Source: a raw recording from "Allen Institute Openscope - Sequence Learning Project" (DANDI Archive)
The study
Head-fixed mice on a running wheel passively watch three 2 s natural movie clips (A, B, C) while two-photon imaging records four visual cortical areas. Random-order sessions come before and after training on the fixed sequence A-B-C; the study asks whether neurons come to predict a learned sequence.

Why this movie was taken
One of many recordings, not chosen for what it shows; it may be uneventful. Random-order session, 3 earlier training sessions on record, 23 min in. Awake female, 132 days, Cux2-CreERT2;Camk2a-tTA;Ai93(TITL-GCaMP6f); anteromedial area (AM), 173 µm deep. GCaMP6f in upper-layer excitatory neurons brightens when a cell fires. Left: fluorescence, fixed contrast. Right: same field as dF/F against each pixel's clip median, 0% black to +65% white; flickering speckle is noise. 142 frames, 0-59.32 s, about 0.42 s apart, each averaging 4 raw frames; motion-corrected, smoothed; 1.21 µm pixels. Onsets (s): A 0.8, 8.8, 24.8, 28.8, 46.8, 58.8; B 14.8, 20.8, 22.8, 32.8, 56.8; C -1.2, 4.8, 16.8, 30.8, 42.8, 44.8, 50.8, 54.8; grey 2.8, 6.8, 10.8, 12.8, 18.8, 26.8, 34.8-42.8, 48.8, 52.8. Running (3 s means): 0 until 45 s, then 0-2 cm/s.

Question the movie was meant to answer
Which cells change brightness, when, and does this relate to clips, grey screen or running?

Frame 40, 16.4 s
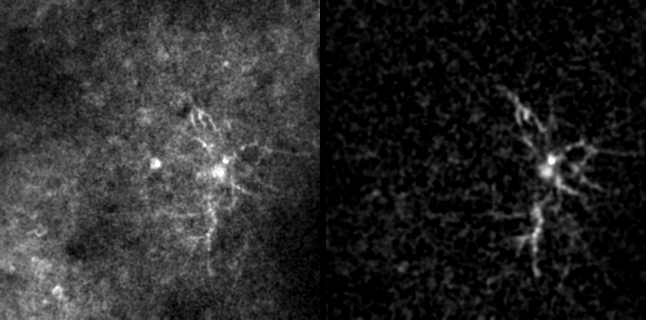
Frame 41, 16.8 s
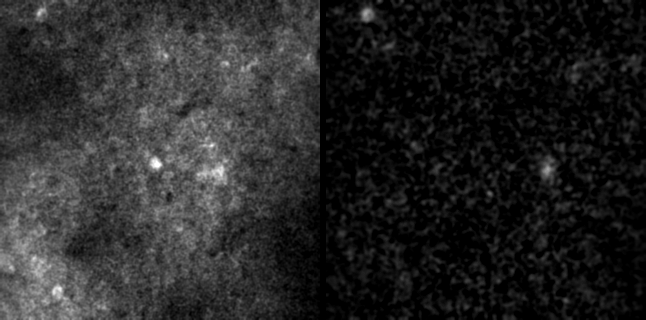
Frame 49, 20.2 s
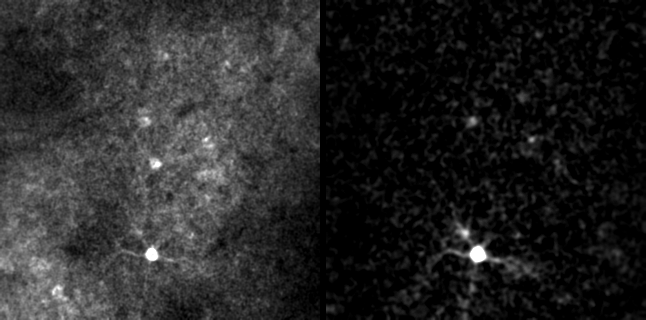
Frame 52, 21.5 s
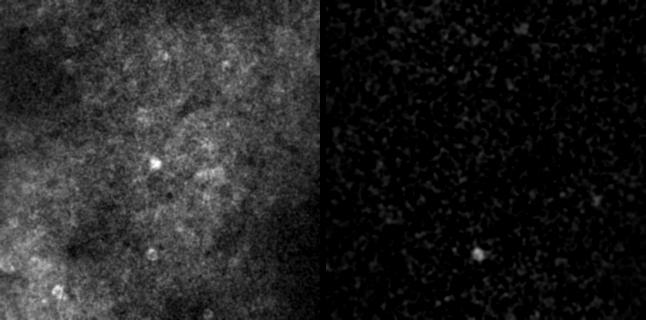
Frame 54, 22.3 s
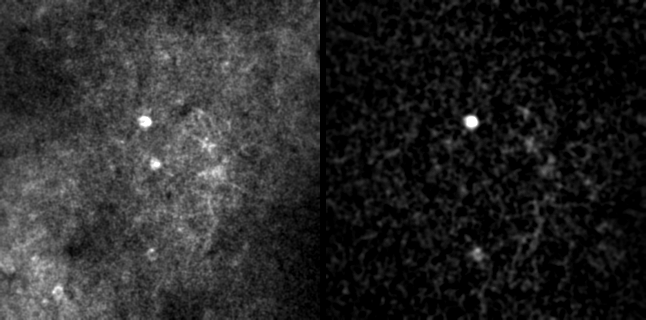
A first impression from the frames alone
The balance between soma and presumed trunk changes from burst to burst. Seen: at 16.4 and 30.3 s the compact spot where branches converge outshines the broader soma; at 33.7 s the soma outshines the spot; at 46.3 s both saturate. By the notes, at 33.2 s dendrites were brightest before the soma. Established: pyramidal dendrites gain calcium from back-propagating spikes and from local dendritic spikes. Inference: some bursts may be dominated by dendritic electrogenesis and others by prolonged somatic spiking. Alternatives are sampling different phases of the same fast-loading, slow-clearing event, dF/F saturation, a small focal shift, or the spot belonging to another cell.

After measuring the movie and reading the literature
Cell body outlasts dendrites, by varying amounts
In one awake mouse neuron the branches flash and fade within about half a second while the cell body glows for a second or two, so the apparent shift between branch and body is mostly a matter of when the picture was taken; two of its four bursts also left about twice as much cell-body light per unit of branch light, which a non-linear indicator could nearly explain.

What cannot be tested here comes first: there are no spikes, voltage, z-stack or full-rate traces, so the reader's dendritic-versus-somatic origin cannot be decided. The evidence is one cell and four bursts.

The frames are as described. Branches and spot lead at 16.4, 30.3 and 33.2 s, the soma catches up at 33.7-34.1 s, and both clip at 46.3 s. Most of this is timing. On never-clipped pixels or cores alike, the spot follows the branches within about 0.3 s, so it behaves like a near-soma dendrite, while the soma behaves like the branch signal smeared over 1.0-1.4 s. At the peak-dendrite frame soma/spot is 0.64, 0.54, 0.55 and 0.73, errors near 0.1. All four cells that could be measured, three here and one in another mouse, show the slower soma. This is published for other pyramidal cells.

Something is left. Summed over each burst, clipped-core soma per unit dendrite is about 4 in bursts 1-2 and about 9 in bursts 3-4. Unclipped pixels agree in direction, though spot/dendrite also rises somewhat there, within overlapping intervals. A second cell, in rec_16014904, varies from 2.4 to 3.7 over three events.

Projection and averaging matter. Each frame averages four raw frames, so the order of compartments within 0.42 s is lost; clipping hides peaks; the dF/F panel exaggerates the spot; and the one-minute excerpt limits the count to four bursts. These could produce the reader's frame-to-frame impression. Averaging alone, with a linear soma, fits the burst sums poorly (143.5 shared gain versus 101.8 separate). With a squared soma response the gap nearly closes (107.8 versus 99.2). Cooperative binding makes such non-linearity expected in GCaMP6. I therefore favour indicator non-linearity plus timing for the residual, and keep extra somatic firing as a rival: slice work shows low-rate spikes can load the soma without the distal dendrites, and dendrites are at baseline while the soma stays high at frames 112-113. Against that rival, the tails of bursts 1 and 4 decay alike.

The electrogenesis idea gets no support: dendritic sums are not larger in the soma-poor bursts. A small focal change in burst 4 is possible but would not explain burst 3.

The record does not discuss this and no source paper was found. The nearest paper opened, on CA3, already reports event-to-event dendrite/soma ratios and somatic durations that vary. What remains is an upper-layer AM example.

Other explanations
- Phase plus linear slow soma only: explains the frames the reader compared, but a shared linear gain fits worse than separate gains. About 5% for the residual.
- Extra somatic firing: see above, about 30%.
- Dendritic spikes dominate bursts 1 and 2: dendrite sums are not larger there (811, 675 versus 915, 737). Calcium alone cannot tell dendritic from back-propagated spikes. About 5%.
- Saturation: real, but the difference remains on unclipped pixels and clipping the soma would shrink it. It may flatten the spot-core ratio. Below 5%.
- Focal shift: no lateral shift, static cell steady; background correlation dips only in burst 4 while burst 3 shows the same excess. About 3%.
- Spot is a separate cell: its time course is dendritic and it lights with the arbor in all four bursts. About 5%, separate question.
- A second soma stacked in depth: centroid unchanged, axial overlap not excluded. About 5%.

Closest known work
- PMC13475495 (opened), nearest: in CA3 neurons of navigating mice the dendrite/soma amplitude ratio varies widely between events, proximal dendrites exceed the soma, the soma is slower, and somatic event duration varies. Same phenomenon; differs in region, dendrites studied and sample size. Left as new: only an upper-layer AM example.
- PMC6974354 (opened): V1 L5, awake. Slower soma; about 40% of somatic transients fade before the tuft; ex vivo low-rate spiking gives soma-only signal. Differs in layer, distal tuft, mainly GCaMP6s.
- PMC6821494 (opened in passages): L2/3 and L5 in ALM, same Ai93 reporter; dendrite modelled as filtered soma; independent L2/3 dendritic activity rare. No per-burst soma excess in passages read.
- PMC6664352 (opened): review; larger somatic volume slows decay, GCaMP6 is non-linear.
- PMC8979587 (opened in passages): branch-dependent spike-evoked calcium in L2/3; not a per-burst soma/dendrite ratio.

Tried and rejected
Against my first reading (extra somatic firing): the squared-soma shared-gain fit, similar tail constants in bursts 1 and 4, some rise in unclipped spot/dendrite, and a background-correlation dip in burst 4. I lowered that reading. For it: a check's systematic residuals, and separate gains still slightly better in a check (8.6 for two extra parameters, using quiet-frame noise that omits extra shot noise in bright frames). A check assumed a noise of 70 units, a check the measured 46, so their sums are not comparable. The power law improved held-out prediction for bursts 1-3 and slightly worsened burst 4. The burst 2 tail fit failed because burst 3 fell in its window. The automatic branching hit in rec_16015118 was noise by eye. My earlier hand sums for rec_16014904 were replaced by computed intervals. No stimulus or running claim is made from four bursts.

